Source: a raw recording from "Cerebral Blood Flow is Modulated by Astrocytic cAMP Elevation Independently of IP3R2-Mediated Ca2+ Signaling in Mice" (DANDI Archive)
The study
Astrocytes wrap the brain's blood vessels. The authors ask whether raising cAMP in mouse cortical astrocytes changes vessel diameter, and whether this needs calcium release through the IP3 receptor type 2. bPAC, a bacterial enzyme that makes cAMP under blue light, was expressed in astrocytes by AAV.

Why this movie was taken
It is one of many recordings, from bPAC and control mice, awake or anaesthetised, made to follow astrocyte cAMP around a light pulse. This one is an awake 11-week-old female C57BL/6j bPAC mouse, with the somatosensory cortex seen from above by one-photon macroscope. Left: Pink Flamindo fluorescence in astrocytes (brighter when cAMP rises); vessels are dark and single cells are not resolved. Right: smoothed brightness change from the first 18 s (mid-grey none, white brighter, black dimmer; range ±20.9%). Blue light is on from 18.9 to 19.9 s; an even flash then is light leaking into the camera. The clip runs 0 to 119.2 s in 150 frames, about 0.8 s apart, each averaging 4 raw frames; it is an excerpt of a longer recording. Motion and bleaching are uncorrected; blood volume, movement and bleaching also change brightness. Scale not recorded; the view may be rotated or mirrored.

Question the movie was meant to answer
Does astrocyte fluorescence or the appearance of the vessels change after the blue-light pulse, and if so when, where and for how long?

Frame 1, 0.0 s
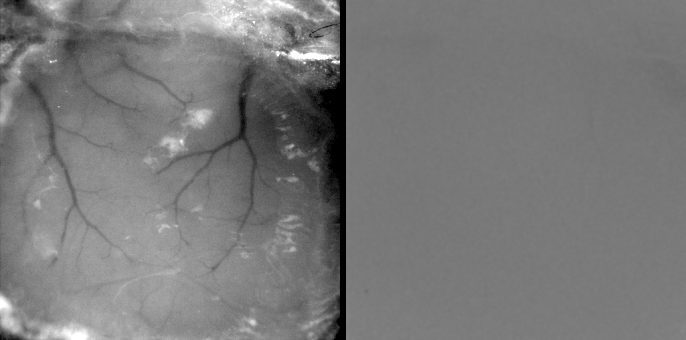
Astrocytes in the somatosensory cortex are at rest here, before any light, with cAMP near its baseline. Their fine processes contact synapses, and their endfeet wrap arterioles, capillaries and venules, so they can sense neuronal activity and signal to the contractile mural cells that set vessel diameter. Normally, noradrenaline and other transmitters raise astrocyte cAMP through Gs-coupled receptors and adenylyl cyclase. Here bPAC bypasses the receptors: a one-second blue pulse should make it convert ATP to cAMP directly in astrocytes, and Pink Flamindo in their cytosol should brighten as it binds cAMP. The test is whether vessel calibre follows.

The pooled Pink Flamindo signal forms a diffuse glow over the cortex, crossed by branching surface vessels that look dark because haemoglobin absorbs light. Two large trunks divide into progressively finer branches; shape alone does not settle which are arteries and which veins. The brightest patches are probably dense expression or overlying tissue rather than local cAMP peaks, since absolute brightness also depends on sensor amount and optics. The change map is almost uniformly mid-grey, so sensor brightness and blood volume both sit close to their pre-stimulus average, although an awake animal may still show spontaneous fluctuations.

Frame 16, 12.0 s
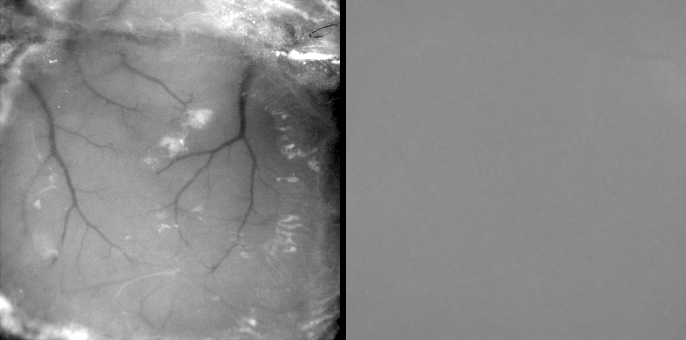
The cortex is fluctuating spontaneously before bPAC has been activated. Pooled brightness dips slightly around 4 s, then rises to a little above its pre-stimulus average by 12 s, a swing of only a few percent. Bleaching would give a steady decline, so it does not explain the rise.

In awake mice, arousal releases noradrenaline, which can raise astrocyte cAMP, while slow arteriolar oscillations change how much light haemoglobin absorbs. A fall in blood volume could therefore brighten the tissue without any cAMP change. The larger trunk near the midline-like border shows faintly darker at the dip and faintly lighter afterwards, which fits a small change in blood content, or slight brain movement. However, the brightening is nearly uniform and includes the margins of the window, so a shared optical or illumination change is also possible.

The vessels keep their branching pattern and show no clear calibre change. Any response to the pulse must exceed this baseline wander.

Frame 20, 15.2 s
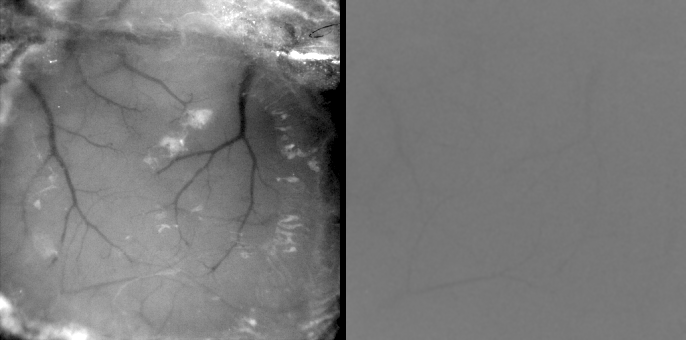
The cortical vessels seem to be taking on more blood spontaneously, before the light pulse. Brightness falls from just under 2% above its pre-stimulus average at 12 s to about 1.3% below it at 15.2 s, and the dimming now has vascular structure. The two large trunks darken faintly around 13 s, fade at 14.4 s and darken again. A thin oblique vessel far from the trunk origins, partly overlain by a pale streak that is not part of it, starts to darken at 14.4 s and is the clearest line by 15.2 s.

More haemoglobin would darken both vessels and the capillary-rich tissue between them, whereas a fall in astrocyte cAMP alone should not pick out vessels. The late-filling vessel may be a dilating arteriole; in awake mice, arousal or movement commonly dilates these through neuronal and neuromodulatory signals. A focus shift as the brain moves could also sharpen vessels, and no widening can be measured. This supports a blood-volume contribution to the baseline wander, so vessel darkening after the pulse will not by itself prove a bPAC effect.

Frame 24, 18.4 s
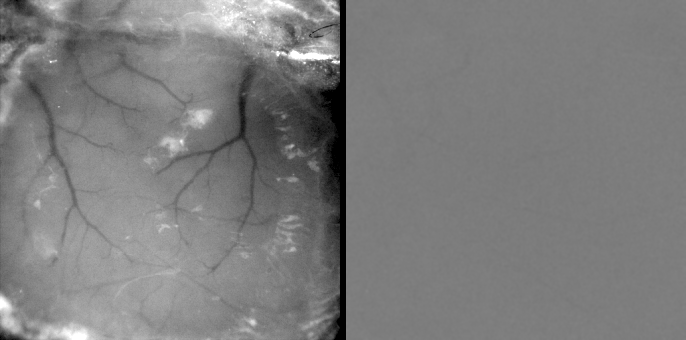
The cortex reaches the end of its pre-stimulus period with no sustained change in cAMP or blood volume. The darkening of the trunks and the oblique vessel at 15.2 s has mostly gone by 16.0 s, and the tissue is near or slightly above its average at 16.8 s. The same vessels darken faintly again at 17.6 s as the whole field dims, then fade by 18.4 s, leaving the map close to mid-grey.

This reversal within about 0.8 s weakens my earlier reading of spontaneous filling or arteriolar dilation, because arterioles usually dilate and relax over seconds. Small brain movements that shift focus, or undersampled breathing and pulse, are now more likely, although brief blood-volume changes remain possible. Astrocyte cAMP is an unlikely cause, since it normally changes more slowly and should not pick out vessels. Vessel branching and calibre look unchanged, so a bPAC response after the pulse should persist across several frames.

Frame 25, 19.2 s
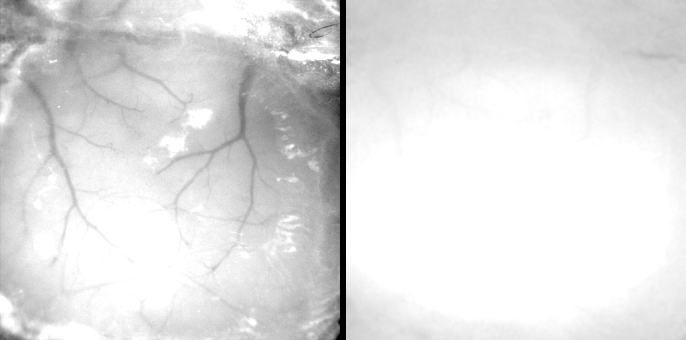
The blue light is now reaching the cortex, so bPAC in the astrocytes should be switching on, but this frame cannot show its product. Light absorbed by the flavin in bPAC's BLUF domain activates its cyclase within a fraction of a second, and the enzyme then converts ATP to cAMP. In hippocampal neurons, cAMP-gated currents peaked 1.2 s after a 50 ms flash to bPAC and then took about 10 s to fall by half (PMC8522238), so cAMP may peak within a second or two of the pulse and need not climb much longer.

The abrupt brightening here is mainly blue light leaking into the camera: it appears within one frame, saturates the change map over much of the cortex and also lifts the window margins, where there is little or no tissue. It is strongest over the lower-central cortex, which probably marks where the beam is most intense, and perhaps where bPAC is driven hardest, rather than a local cAMP peak.

The trunks and branches that remain visible keep their course and show no clear calibre change. The astrocyte response can be judged only once the light is off.

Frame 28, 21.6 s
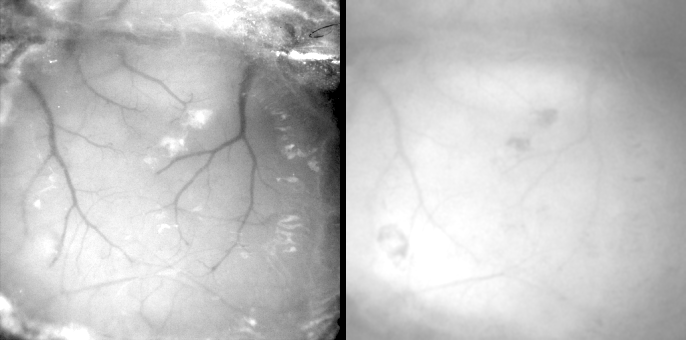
The Pink Flamindo signal stays raised across the cortex for more than a second after the light ends, as expected if bPAC has raised astrocyte cAMP. At 21.6 s central cortex is about 17% above baseline and the cortex beside the lower left trunk about 20%, while the outer margins have fallen much closer to baseline. In a control mouse of the same study the field was back within its pre-light range by 20.8 s.

The signal is highest at 20.0 s and then declines. That frame still holds leaked light, since the control reads about 4% there too. Blue light can also transiently photoactivate mApple-based red sensors, but in R-GECO1 that state decays with a half-life below 1 s (PMC3586699), so it should add little by 21.6 s.

The bright patches gain proportionally less, which suggests overlying, unresponsive material. Both trunks and their branches stand out darker at 21.6 s than at any time before the light, the left one most. More blood in the surface vessels would explain this and part of the tissue dimming. It is more than the earlier flicker, but there is no measurable widening.

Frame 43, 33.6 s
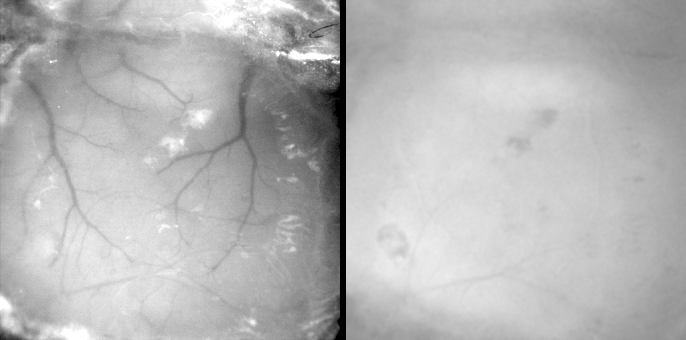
Surface vessels take on extra blood, or gain contrast, for a few seconds after the pulse, on top of a lasting rise in astrocyte cAMP. Both trunks and nearly all their branches are darkest at 22.4 s, about 2% below their flanks and some three times the largest pre-light dip, then clear by about 24 s. Tissue dips with them, from 17% above baseline to 15%, and recovers to 18% at 25.6 s. Trunk width changes by less than about 3%. In another recording from this mouse the trunks also darkened after the pulse, but not in a control mouse. Arousal, focus or direct light-driven dilation, known from mice without light-sensitive proteins (PMC5290324), could cause it without bPAC.

The signal then falls slowly, to about 13.5% at 33.6 s, as phosphodiesterases outpace relaxing bPAC. In the control it did not outlast the pulse, which argues against photoactivated sensor.

The thin oblique vessel nearly regains baseline contrast around 25 s, then stays about 1.2% darker than its flanks from 26.4 s, with faint lines crossing the left trunk. This may be arteriolar filling. Alternatively, tissue along this vessel may simply respond less. Sideways movement is below 0.1 px, too small to explain it.

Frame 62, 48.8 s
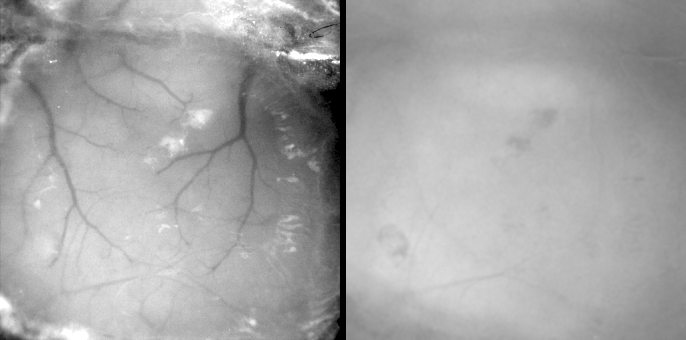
Astrocyte cAMP is probably being cleared slowly, with phosphodiesterases now outpacing bPAC as it relaxes in the dark. Pink Flamindo dims gradually and almost everywhere from 33.6 to 48.8 s, yet central cortex is still about 10% above baseline 29 s after the pulse. Margins dim too, and the corner beyond the right trunk is near baseline, so bleaching or a shared optical drift may steepen the apparent decline.

Both trunks become slightly lighter than the surrounding tissue around 41.6 to 46.4 s, most clearly at 44.0 s, then largely blend back by 48.8 s. The oblique vessel stays about 1% darker than its flanks and is fully dark at 44.0 s, when the trunks are palest; it weakens briefly around 46.4 to 48.0 s and recovers at 48.8 s. A blood loss or focus shift shared by all vessels does not fit this. Arteriolar filling with better-oxygenated venous blood could produce the contrast, but the oblique vessel's darkness may also come from tissue along it that gained less signal. No widening is measurable.

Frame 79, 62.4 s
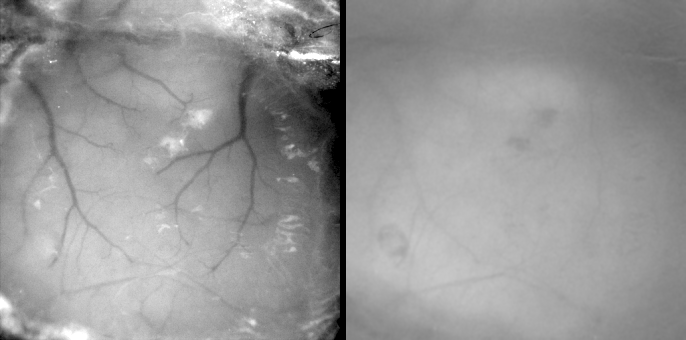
Astrocyte cAMP probably continues its slow return toward baseline: most of the cortex keeps losing Pink Flamindo signal, yet remains above its pre-stimulus level more than 42 s after the pulse, by about 8% in central cortex. The midline-like border is now close to baseline, while central and lower cortex keep the larger excess. This pattern fits gradual cAMP hydrolysis after bPAC relaxes, with bleaching probably adding to it.

The vessels fluctuate on top of this decline. At 56.0 s and again at 62.4 s, the trunks darken faintly as the field dims; between these, at 60.0 s, the right trunk turns pale and the oblique vessel is at about half its later contrast, before returning clearly at 62.4 s. Brief changes in blood content could cause this, as could focus shifts. The oblique vessel follows the trunks at 60.0 and 62.4 s but not clearly at 56.0 s, and its average darkness is shrinking along with the tissue signal. That weakens the case for lasting filling and favours tissue along the vessel that responds less. Calibre shows no measurable change.

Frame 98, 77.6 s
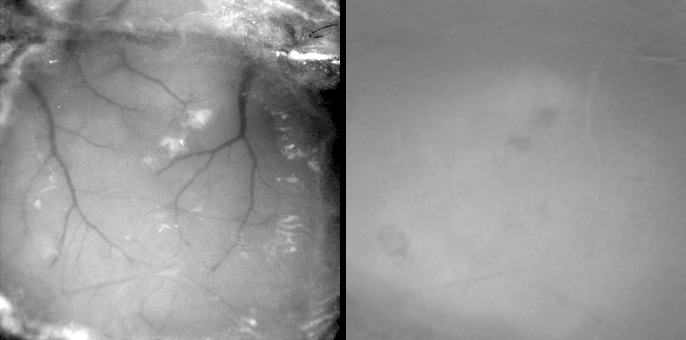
Astrocytes probably still hold part of their cAMP excess almost 58 s after the pulse. Pink Flamindo dims slowly between 62.4 and 77.6 s, but central cortex remains about 7.5% above its pre-stimulus level, roughly two fifths of its value just after the pulse. The midline-like border is now at or slightly below baseline, which suggests that bleaching or drift adds to the decline expected from cAMP hydrolysis.

The right trunk is pale intermittently from 64.8 s, most clearly at 68.8 s and again from 76.8 to 77.6 s, and weakens at 72.8 s; at 77.6 s its branches also show. It may contain less blood, through narrowing or lower filling, or more oxygenated blood that absorbs differently. A single pale line fits this better than sideways movement, which should give paired dark and pale edges, but defocus remains possible. The oblique vessel is weaker around 70.4 s yet darker again at 77.6 s, opposite to the trunk, so the vessels do not all change together. No calibre change is measurable.

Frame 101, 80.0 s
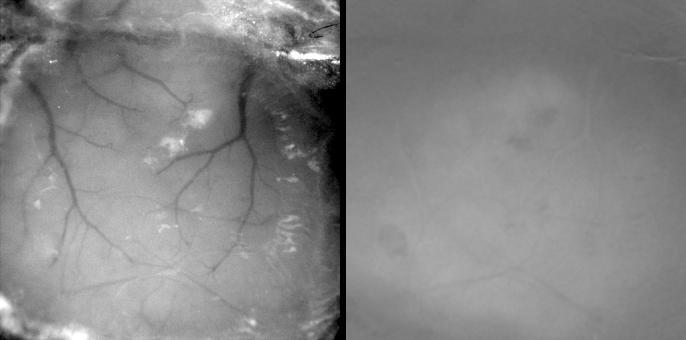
The cortex probably takes on slightly more blood over these 2.4 s, on top of the slow fall in astrocyte cAMP. The whole field dims stepwise, faster than the gradual decline since 62.4 s, leaving only a small excess over central and lower cortex. The oblique vessel darkens as this happens, and its second limb becomes visible by 79.2 to 80.0 s.

The trunks do not follow. The right trunk's paleness nearly vanishes at 78.4 s and returns faintly, while the left trunk's lower branches darken at 78.4 to 79.2 s before a faint pale line appears along the trunk at 80.0 s. Arteriolar filling with better-oxygenated venous blood could produce this contrast, but these reversals within a frame or two also suit focus shifts, and margin dimming suggests a shared optical component.

The same pairing of field dimming with a darker oblique vessel occurred at 15.2 s, before the light, so it is probably spontaneous rather than bPAC-driven. No calibre change is measurable.

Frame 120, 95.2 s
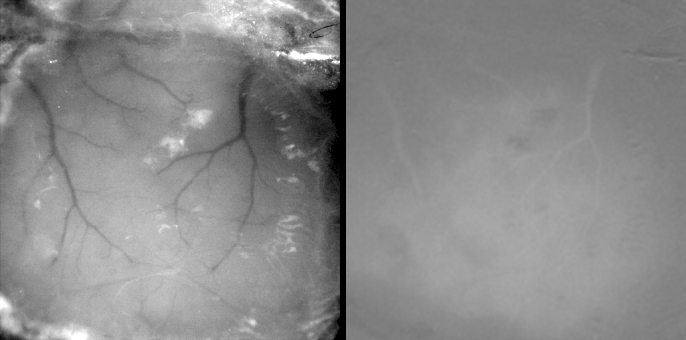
Astrocyte cAMP probably remains a little above rest. Pink Flamindo keeps fading from 80.0 to about 92.8 s, leaving central and lower cortex about 4% above baseline, roughly a fifth of the early rise, while the cortex near the midline-like border has fallen slightly below baseline at 92.8 s. The excess beside the lower left trunk, where the signal rose most, has shrunk to match that of central cortex. Because the border undershoots, bleaching or drift must contribute, so the true residue cannot be read from this number.

At 94.4 s and still at 95.2 s the cortical vessels probably hold less blood, at least briefly. Both trunks, their branches and a vessel between their upper parts become clearly pale, most strongly at 94.4 s, the oblique vessel nearly disappears, and the tissue brightens slightly. Less haemoglobin would explain all of these together, perhaps through spontaneous constriction. However, fine edges also appear at the window's far margin, so a focus shift is just as plausible. The change comes about 75 s after the pulse, resembles the paling at 44.0 s and shows no measurable narrowing, so it cannot be credited to bPAC.

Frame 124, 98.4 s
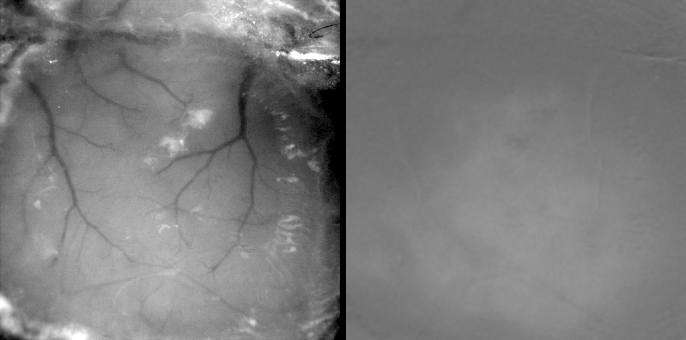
The cortical vessels probably regain blood after the brief paling at 95.2 s. The left trunk and the vessel between the trunks lose most of their paleness by 96.0 s, and the right trunk by 97.6 s. The oblique vessel darkens over the same frames and is clearest at 97.6 s, when the left trunk's lower branches also look dark. Dimming of the whole field fits more haemoglobin in the capillary-rich tissue.

The pattern is not one simple refill. By 98.4 s the right trunk is faintly pale again and the oblique vessel weaker, although the field is dimmer still. Brain movement or focus shift could change vessel contrast, while dimming of the margins points to a shared optical component.

The dimming is too fast to be credited to cAMP clearance alone. A small Pink Flamindo excess remains over central and lower cortex about 78 s after the pulse, with the region near the midline-like border below baseline. No calibre change is measurable, and the pairing again resembles the pre-light fluctuation.

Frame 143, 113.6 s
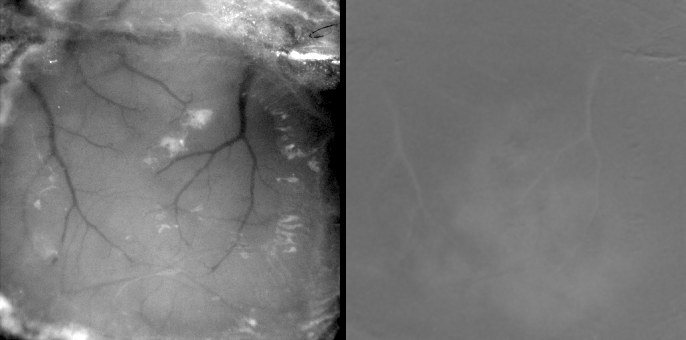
Astrocyte cAMP has probably returned most of the way to rest, but this signal can no longer show when it gets there. Pink Flamindo keeps dimming from 98.4 to 113.6 s: central and lower cortex fall to about their pre-stimulus level, and much of the surrounding cortex, including near the midline-like border, is now about 3% below it. cAMP clearance alone need not undershoot, so bleaching, drift or added blood probably contributes. The centre still exceeds its surroundings, so a small residual cAMP excess may be hidden; uneven bleaching could look the same.

Both trunks are repeatedly paler than the tissue, weakly at 108.8 s and clearly at 113.6 s. Unlike at 95.2 s, the field is dimming, so a general loss of blood does not explain this. Better-oxygenated venous blood or local emptying is possible, as is a focus shift. The oblique vessel is darker at 100.8 and 108.8 s and weaker at 113.6 s. Calibre shows no measurable change.

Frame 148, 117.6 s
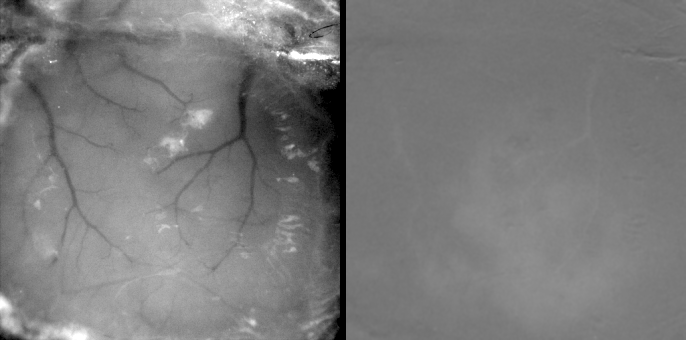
The cortical vessels probably lose some blood briefly and then refill. By 114.4 s both trunks, their finer branches and the vessel between them are paler than the surrounding tissue, and the whole field brightens slightly, as less haemoglobin would predict. The paleness is just as strong at 115.2 s, eases from 116.0 s and is only faint by 117.6 s, while the tissue stays brighter until about 116 s before dimming again. The oblique vessel is barely visible throughout.

This repeats the 95.2 s pattern, so the paleness at 113.6 s may have been the start of this episode rather than a separate change in venous oxygenation. The edge at the window's far margin stays much the same as the trunks pale and recover, which argues weakly against sideways movement but not against a focus shift.

A rise this quick, including the vessels, is not new astrocyte cAMP. Central and lower cortex still exceed their surroundings, so a small residue remains possible. Vessel calibre shows no measurable change, and nothing ties this episode to bPAC, nearly 98 s after the pulse.

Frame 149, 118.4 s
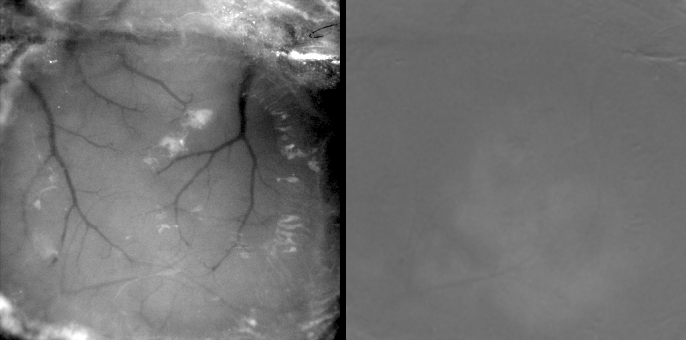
The cortical vessels probably finish refilling after the brief paling at 114.4 s. Within one 0.8 s frame the whole field dims by about 2%, the trunks' remaining paleness almost disappears and the oblique vessel, barely visible at 117.6 s, returns as a thin dark line. More haemoglobin in surface vessels and capillary-rich tissue would explain all three changes. The pairing is the one seen at 15.2 s, before the light, although this step is larger than any single-frame step in that period (up to 1.5%) and resembles the one at 97.6 s. The dimming includes the margins, so a focus shift or shared optical change is equally possible.

Astrocyte cAMP is unlikely to fall this fast or to pick out vessels. Central and lower cortex are now near their pre-stimulus level and still brighter than their surroundings, which lie below it. A small cAMP residue may therefore remain, but uneven bleaching could leave the same pattern. The vessels keep their branching with no measurable calibre change, and nothing links this fluctuation to bPAC.

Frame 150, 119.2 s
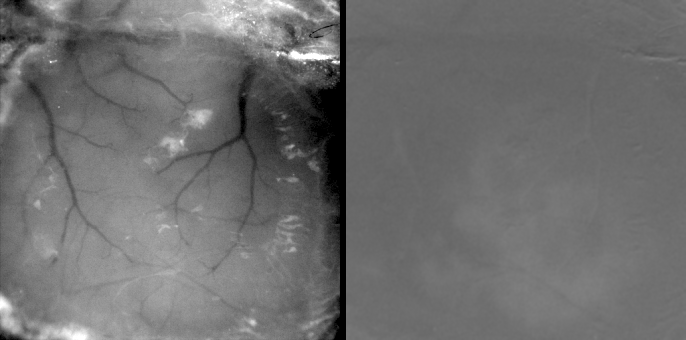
The cortical vessels do not stay refilled: within one 0.8 s frame both trunks turn faintly pale again. The oblique vessel's dark limb nearly vanishes, while its other limb shows as a faint dark line. The surrounding tissue hardly changes, so a general loss of blood does not fit. Opposite changes in two limbs of one vessel, with no measurable sideways shift between the two frames, favour a focus change. My 118.4 s reading of a completed refill was therefore too strong.

The astrocyte signal does not visibly change. Central and lower cortex remain near or just below their pre-stimulus level and brighter than their surroundings, so a small cAMP residue or uneven bleaching is still possible. Over the whole clip, Pink Flamindo rose after the pulse and decayed over roughly 90 s, consistent with bPAC-made cAMP being cleared; in a control mouse of the same study no rise outlasted the pulse. Vessel contrast fluctuated before and after the light, most strongly in the trunks around 22.4 s, with no consistent calibre change.

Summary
Astrocytes wrap cortical vessels with endfeet and can influence the mural cells that set vessel diameter. Here blue light drives bPAC to make cAMP inside astrocytes, bypassing their receptors, and Pink Flamindo reports it. Before the pulse (0–18.4 s) the signal wandered by about 2% either way and vessel contrast flickered. The flash at 19.2 s is mainly leaked light. Afterwards the astrocyte signal stayed raised across most of the cortex. In central cortex it was about 17% above baseline at 21.6 s, 18% at 25.6 s, 8% at 62.4 s and 2% at 98.4 s, and near or just below its pre-stimulus level by 119.2 s. This fits phosphodiesterases clearing cAMP as bPAC relaxes, with bleaching or drift probably steepening the fall. Both trunks darkened briefly after the pulse, most at 22.4 s, as the tissue dipped, and cleared by about 24 s. The thin oblique vessel looked darker from 26.4 s to about 80 s, fading as the tissue signal did. The trunks paled intermittently later, notably at 94.4 and 114.4 s.

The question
Partly. Astrocyte fluorescence clearly rises after the pulse and outlasts it. The rise is widespread, weaker near the midline-like border, halves by about 64 s and lasts roughly 60–80 s; its end is hidden by drift below baseline. cAMP is the likely cause: in a control mouse of the same study the signal was back in its pre-light range by 20.8 s, and photoactivation of a related mApple sensor decays in about a second (PMC3586699).

Vessel appearance also changes. The trunk darkening at 21.6–23.2 s is about three times the largest pre-light dip. The trunks also darkened after the pulse in another recording from this mouse, but not in the control. It could be added blood, a focus change or arousal, so a cAMP effect on vessels is not established. Trunk width changed by less than about 3% then, and no consistent widening followed.

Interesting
1. Trunks and branches darkened together within about 3 s of light onset, then cleared while the cAMP signal stayed high. Blood volume may have risen briefly; blue light alone can dilate arterioles in mice without light-sensitive proteins (PMC5290324). Confidence: low to moderate. Test: two-photon diameter imaging with arteries and veins identified, in bPAC and control mice at the same light dose.

2. The oblique vessel darkened again from 26.4 s, while the trunks later paled. It may be a filled arteriole, with better-oxygenated blood in veins. However, its darkness shrank with the tissue signal, as poorly responding tissue along it would produce, and it also darkened at 15.2 s. The pale streak near it is separate, present throughout. Confidence: low. Test: two-wavelength reflectance imaging of haemoglobin, with focus and arousal recorded.

3. The rise was largest beside the lower left trunk, but the last excess, at 92.8–119.2 s, lay in central and lower cortex. A larger rise therefore did not last longest. Clearance, blood volume or bleaching may differ between regions. Confidence: low to moderate. Test: vary the dose, move the beam, add phosphodiesterase inhibitors, and compare mice lacking bPAC.

